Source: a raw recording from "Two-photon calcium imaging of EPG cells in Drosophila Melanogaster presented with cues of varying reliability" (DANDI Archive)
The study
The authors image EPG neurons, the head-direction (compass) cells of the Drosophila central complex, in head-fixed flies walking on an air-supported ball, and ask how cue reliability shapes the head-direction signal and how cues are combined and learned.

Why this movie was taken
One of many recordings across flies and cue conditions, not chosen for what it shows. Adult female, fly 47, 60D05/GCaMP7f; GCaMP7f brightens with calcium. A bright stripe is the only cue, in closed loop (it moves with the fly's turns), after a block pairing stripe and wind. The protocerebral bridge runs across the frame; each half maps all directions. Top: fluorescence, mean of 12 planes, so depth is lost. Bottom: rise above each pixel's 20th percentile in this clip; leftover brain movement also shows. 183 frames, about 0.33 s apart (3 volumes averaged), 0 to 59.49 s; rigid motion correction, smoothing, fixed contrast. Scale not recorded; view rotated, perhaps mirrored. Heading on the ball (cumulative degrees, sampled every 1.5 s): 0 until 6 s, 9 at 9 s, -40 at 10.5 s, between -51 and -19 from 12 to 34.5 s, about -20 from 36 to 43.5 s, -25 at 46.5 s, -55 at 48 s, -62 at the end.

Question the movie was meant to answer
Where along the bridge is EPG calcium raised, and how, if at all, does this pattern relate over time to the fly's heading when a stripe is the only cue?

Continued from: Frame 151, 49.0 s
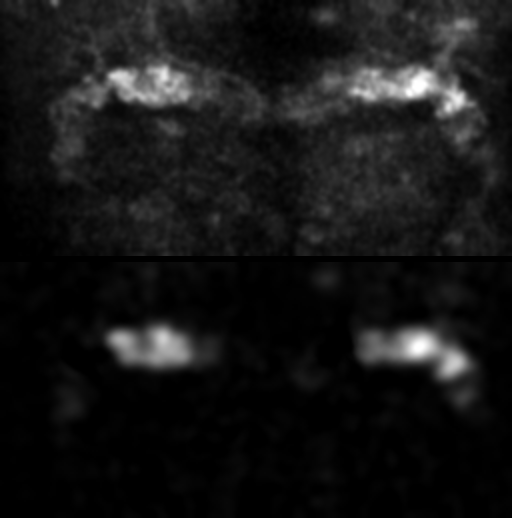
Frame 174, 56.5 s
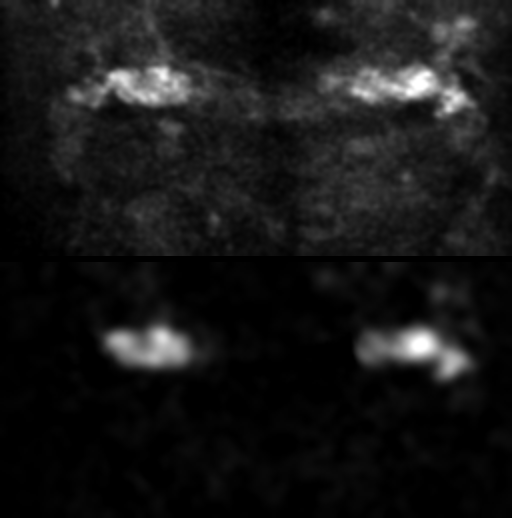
The ring attractor lets its compass bump creep forward for about three seconds, then retreats and partly recovers. Until 52.3 s both copies edge on by about a third of a glomerulus, roughly 15 degrees, while heading is steady at -56 degrees. EPG calcium rises further out along the arm in one half and further inward in the other. Recurrent excitation probably sustains the bump, and the creep at constant heading suggests slow offset drift.

From 52.6 to 54.6 s, EPG calcium rises in the medial lobe of one half as the lateral lobe dims, and in the other half it spreads outward. Both copies retreat by nearly one glomerulus, about 40 degrees, then regain about half of this by 55.9 s and hold to 56.5 s. A turn and counter-turn through PEN imbalance probably explains this: heading goes from -56 at 52.5 s to -49 at 54 s and -62 at 55.5 s, the right directions, though much smaller than the bump's swing. The peaks brighten during this retreat, but only to about the level the same glomeruli showed at 47.4 s, so position could explain the change as well as movement drive.

The bump stays in the advanced part of the bridge while heading stays between -49 and -62 degrees, which makes overshoot still less likely than an offset change or high gain.

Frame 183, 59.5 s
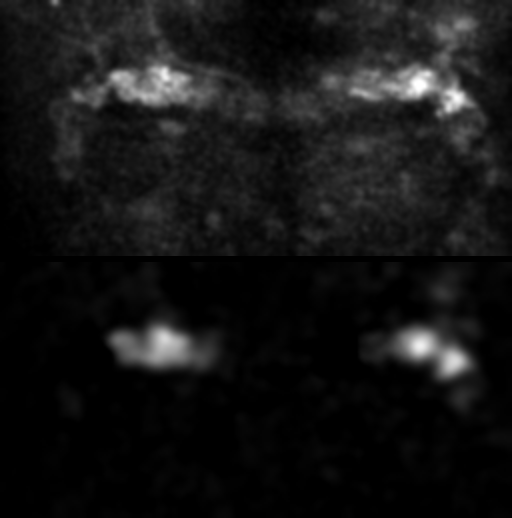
The ring attractor carries its compass bump slightly forward as the recording ends. A small advance by 57.5 s is undone by 58.2 s, then a slower one builds from 58.8 to 59.5 s. In one half, EPG calcium drains from the medial side of the active patch while the outer arm strengthens. In the other half, the outer lobe dims and a more medial neighbour begins to glow. In both halves this is the advance direction, by roughly a third of a glomerulus, about 15 degrees, probably through mild PEN imbalance or slow drift.

The sign rule allows a small negative turn, but heading reads -62 degrees at 55.5, 57 and 58.5 s, so the last shift looks more like drift, unless the fly turned after the final sample. The bump ends a little beyond its 49.0 s position, as heading has gone from -55 to -62, so the direction fits over the longer span. Overall, one bump is preserved throughout and its larger moves mostly match the fly's turns in direction, but with the stripe alone in this clip they are not one-to-one with sampled heading.

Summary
EPG neurons keep one calcium bump on the ellipsoid body ring, and the bridge shows it once in each half. In other work, recurrent excitation and broad inhibition hold the bump, PEN input shifts it during turns, and visual inputs tie it to cues. Here the two copies moved together throughout.

At 0 s the bump straddled the map's seam, at the outer ends and beside the midline, and it crept forward while heading stayed at zero. It advanced by 8.8 s, reversed by 9.2 s, then advanced again and held by 10.8 s, as heading reached -40 degrees. It rocked over a narrow stretch until about 30 s, then retreated fast to near the seam at 32.4 s, with one swing forward and back by 35 s. From 36.6 to 42.8 s it was dim, near its starting region, and drifted by about 25 degrees and back while heading stayed near -20. It advanced from 43 s, retreated at 46.4 s, then advanced to the far part of the bridge by 49 s. It stayed there to the end, apart from a 40-degree retreat at 54 s and its partial recovery, and was moving slightly forward in the last second.

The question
The movie answers the first part clearly and the second partly. Calcium is raised in one compact group of glomeruli per half, matching one bump seen twice; at 0 s the seam splits it into four patches. The bump relates to heading in direction: advance goes with negative turning. Across the clip position and sampled heading correlate strongly (r about -0.87), and several swings pair with turns (10.8, 21-24, 33-35, 46.7-48 and 54 s). The size does not match: the bump moves about 2.5 degrees per degree of heading, and it drifts by 15 to 40 degrees while heading is constant (0-6, 36-43 and 49-52 s). Within 12-30 s, when heading varied little, the sampled correlation is weak. Heading every 1.5 s cannot resolve the fast swings. In a wind-only clip of the same fly the bump moves about one degree per degree, in the same direction, and in stripe-only clips of two other flies the size of the relation is also close to one. The excess therefore belongs to this stretch and not to the stripe as a cue in general.

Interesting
1. The bump's offset seems to take two values. While heading is constant and the bump dim (0-6 and 36-43 s) it sits near the seam; at most other times it lies 80 to 100 degrees further on than one-to-one tracking from there would predict. The change starts with brightening, around 7-10 and 43-48 s, partly before the sampled turn. Weaker anchoring in a still fly, or focal movement of a dim signal, could cause this. I am moderately sure of the two offsets, unsure of the cause. A general timing error is unlikely, because the match is best with the bump about 0.3 s behind heading, though two large turns dominate that estimate. Full-rate heading with forward speed, over many stops, would test it.

2. The copies exchange shape: one is a single peak while the other has two lobes, and they swap (16.7, 23.9 s). The halves probably sample heading half a step apart, as known anatomy suggests. Moderately sure; simultaneous ring and bridge imaging, with glomeruli segmented, would test it.

3. Bump strength depends on position and on something else. The same glomeruli near the seam were much brighter during the fast swing at 32.4 s than when heading was steady (36-43 s), which points to movement drive, while the later dimming and the brightening at 54 s can be explained by position. Focal movement could contribute. Regressing amplitude on walking speed, with position controlled and a calcium-insensitive reference label, would test it.

